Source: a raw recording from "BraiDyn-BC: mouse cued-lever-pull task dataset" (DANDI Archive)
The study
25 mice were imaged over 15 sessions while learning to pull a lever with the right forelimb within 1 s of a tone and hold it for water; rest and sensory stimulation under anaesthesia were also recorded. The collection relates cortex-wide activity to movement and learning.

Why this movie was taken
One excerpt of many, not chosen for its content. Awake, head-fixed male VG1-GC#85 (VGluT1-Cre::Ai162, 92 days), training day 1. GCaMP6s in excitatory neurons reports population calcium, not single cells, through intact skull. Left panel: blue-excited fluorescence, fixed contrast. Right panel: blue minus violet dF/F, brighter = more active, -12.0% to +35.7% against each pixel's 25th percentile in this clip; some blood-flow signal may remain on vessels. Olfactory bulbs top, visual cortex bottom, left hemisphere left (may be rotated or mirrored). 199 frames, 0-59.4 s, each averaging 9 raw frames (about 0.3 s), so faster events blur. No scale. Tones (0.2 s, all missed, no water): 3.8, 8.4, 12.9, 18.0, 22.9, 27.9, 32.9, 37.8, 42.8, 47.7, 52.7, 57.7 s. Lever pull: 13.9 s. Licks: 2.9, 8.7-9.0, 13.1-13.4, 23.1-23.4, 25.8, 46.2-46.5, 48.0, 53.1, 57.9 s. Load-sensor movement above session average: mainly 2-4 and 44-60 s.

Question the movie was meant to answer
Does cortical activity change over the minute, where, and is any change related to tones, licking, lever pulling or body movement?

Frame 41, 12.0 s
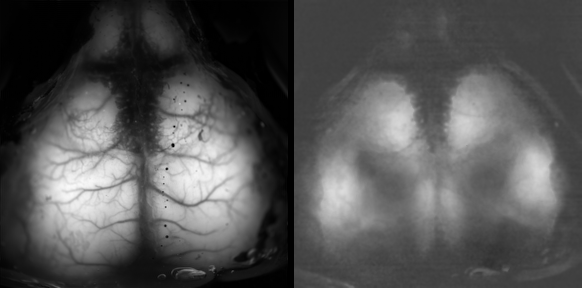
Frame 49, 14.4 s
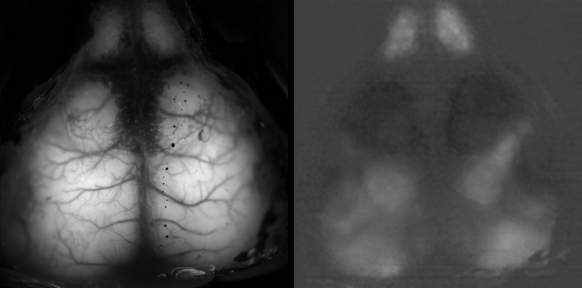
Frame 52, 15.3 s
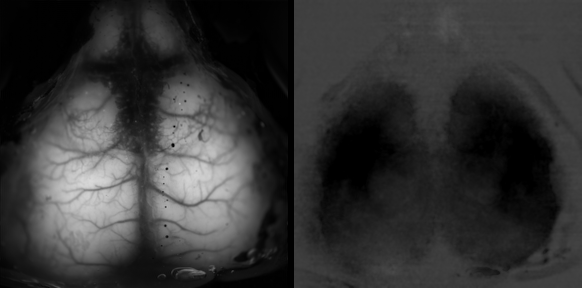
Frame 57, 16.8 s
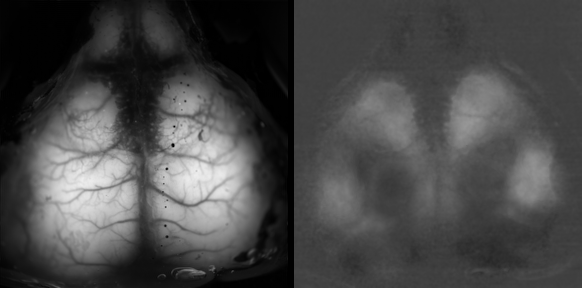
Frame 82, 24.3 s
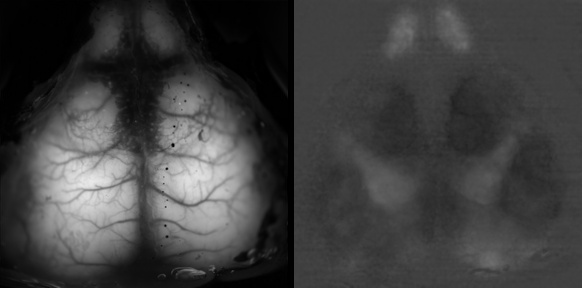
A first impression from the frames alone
Bulbs are usually low when the frontal-lateral network is strong, which argues against sniff-linked whisking as its driver. Seen: the bulbs sit at or below reference during many frontal-lateral or widespread active states (16.8, 20.1, 21.9, 30.3-30.6, 32.1, 35.4-35.7, 40.5 s) and stay bright when cortex is quiet (9.9, 15.0, 27.0 s). The notes call the two independent, but this looks closer to an inverse relation at low body movement. Established: exploratory whisking and fast sniffing are usually coupled in rodents. Inference: if bulb signal follows sniffing, strong lateral 'whisker' activity with dim bulbs fits internally generated cortical drive, or whisking without sniffing, better than exploratory whisking. Feedback or neuromodulatory inhibition of the bulb is also possible. Exceptions exist: the bulbs are neutral to slightly bright at 12.0, 39.0 and 42.3 s, and bright with the network at 57.6-57.9 s during movement.

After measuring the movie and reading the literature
Smell bulbs brighten when the mouse moves
In one minute from one mouse the olfactory bulbs tend to be dim when frontal and side cortex is active; bulb brightness followed body movement in all five awake clips but the opposition appeared in only one of them, and whether the mouse was whisking or sniffing was not measured.

Two things could not be tested and come first: whether the mouse whisked or sniffed, and what caused the pattern. No video or airflow was available, and movement is known only as 2-s means.

The first reader read the frames correctly. At all nine chosen times the bulbs are 0.7-3.6% below reference while frontal and lateral cortex is bright, and the named exceptions exist. The chosen times overstate the pattern, because the reference is the bulb's own lowest quarter. Across the clip the correlation is -0.42 (p=0.005 against phase-randomised traces), steady under moved boxes, and present in blue light alone.

It is not a rule about stillness. It is similar in moving bins (-0.33), weakly positive in the longest still stretch (+0.29, 27.9-43.5 s), and absent in the late movement (+0.02, 44-60 s). With cortex low in still frames, the bulb is clearly bright in only 43%.

The inverse relation is in 1 of 5 awake movies, and not in the same mouse next day (+0.18). What repeats is that the bulb brightens with body load, in 5 of 5 awake movies (one with poor bulb signal). Frontal-lateral activity falls with load only here; in the other four it rises. So a shared dependence on behavioural state predicts the signs. It does not finish the account: after removing load, a rank partial of -0.39 remains, and the relation is already there before the large movement (-0.42, 4-44 s). Small movements, arousal, breathing, a true bulb-cortex link or chance in one minute could supply the rest. A bulb dip precedes 18 of 23 still peaks in this mouse over two days but 7 of 12 in three others; I chose the windows after seeing the curves.

The whisking inference stays open. Sniff bursts brighten the awake bulb in clean air (PMC3610170), so a dim bulb speaks against fast sniffing, not against whisking or mouth movement with ordinary breaths. The lateral spot also lies about 30-40 pixels in front of this mouse's whisker-pad response, so it may be another part of the face map; only two stimuli support that.

The nearest paper is the source itself, which says bulb activity matches pupil dilation while motor and somatosensory areas behave differently. Barrel-cortex suppression with running is known (PMC5883328), but four of the five awake movies do not show such a fall in this network. What is left as new is small: an opposite sign in one excerpt. Whole sessions with face video and full-rate load would decide it.

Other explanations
Not mutually exclusive, all untested as causes.
1. Small facial/whisker movement with slow breathing (about 45%): for, site in front of the tactile response; against, no licks at 28-43 s, no video.
2. Internally generated events without whisking (about 30%): for, load 0.1-0.3 at 28-43 s; against, load cell may miss the face.
3. Feedback or neuromodulatory suppression of bulb (about 12%): for, load-independent remainder (-0.39/-0.24) and dip before still peaks in 18 of 23 events in this mouse over two days; against, +0.29 at 27.9-43.5 s, 7 of 12 in other mice, and no zero-lag inverse next day. The dip windows were chosen after seeing the lag curves, so the count is exploratory.
4. Chance slow trends (about 25%): one minute, several tests, p 0.005-0.15 depending on window.
5. Blood flow/correction (about 5%): blue alone agrees in sign; violet estimated only.

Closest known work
Nearest: PMC12307678 (opened in part): same data, bulb follows pupil while motor/somatosensory areas behave differently; pull-aligned, no inverse relation. 
PMC3610170 (opened passages): sniff bursts raise whole-bulb mitral/tufted calcium even in clean air; no cortex; high sniff rates may attenuate.
PMC5883328 (opened passages): running depolarises limb areas and hyperpolarises barrel cortex; voltage, no bulb. Supports only this clip: frontal-lateral rises with load in the other 4 awake movies.
PMC4887653 (opened passages): review, mainly rat; breathing, basal as well as sniffing, resets whisking.
PMC7378796 (opened passages): bulb locks to sniffing; no cortex.
PMC13326863 (abstract only): whisking bouts without locomotion.
Left as new: only the paired opposite sign in one clip, with a small load-independent part.

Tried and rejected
Could the rendering make it? The 25th-percentile reference decides what looks 'below' zero and makes the quiet bulb look flat, so 'at or below reference' is partly built in; it does not set the sign of a correlation. Damping of dim pixels shrinks bulb amplitude only. 0.3-s averaging hides sniff and whisk cycles, so neither is testable. A 60-s excerpt of a 30-min session, with one long movement bout, can produce slow inverse trends; this remains open. Blood flow, drift, background and ROI placement rejected as sources.
Against my earlier reading (all movement): a check, negative before 44 s and after removing load.
Other results: in three awake task movies the bulb rises about 0.9 s after frontal-lateral activity (r 0.42, 0.77, 0.60), but not significantly here (0.23, p=0.48); the anaesthetised movie shows a similar curve (0.38 at 0.6 s) although its bulbs are near noise, so part of that lag may be non-behavioural. Event-triggered averages here: -0.75% at peak, no later rise. Not run: full sessions, full-rate load, video, airflow, whisker map with more stimuli. Searches found no paper imaging both for this relation.

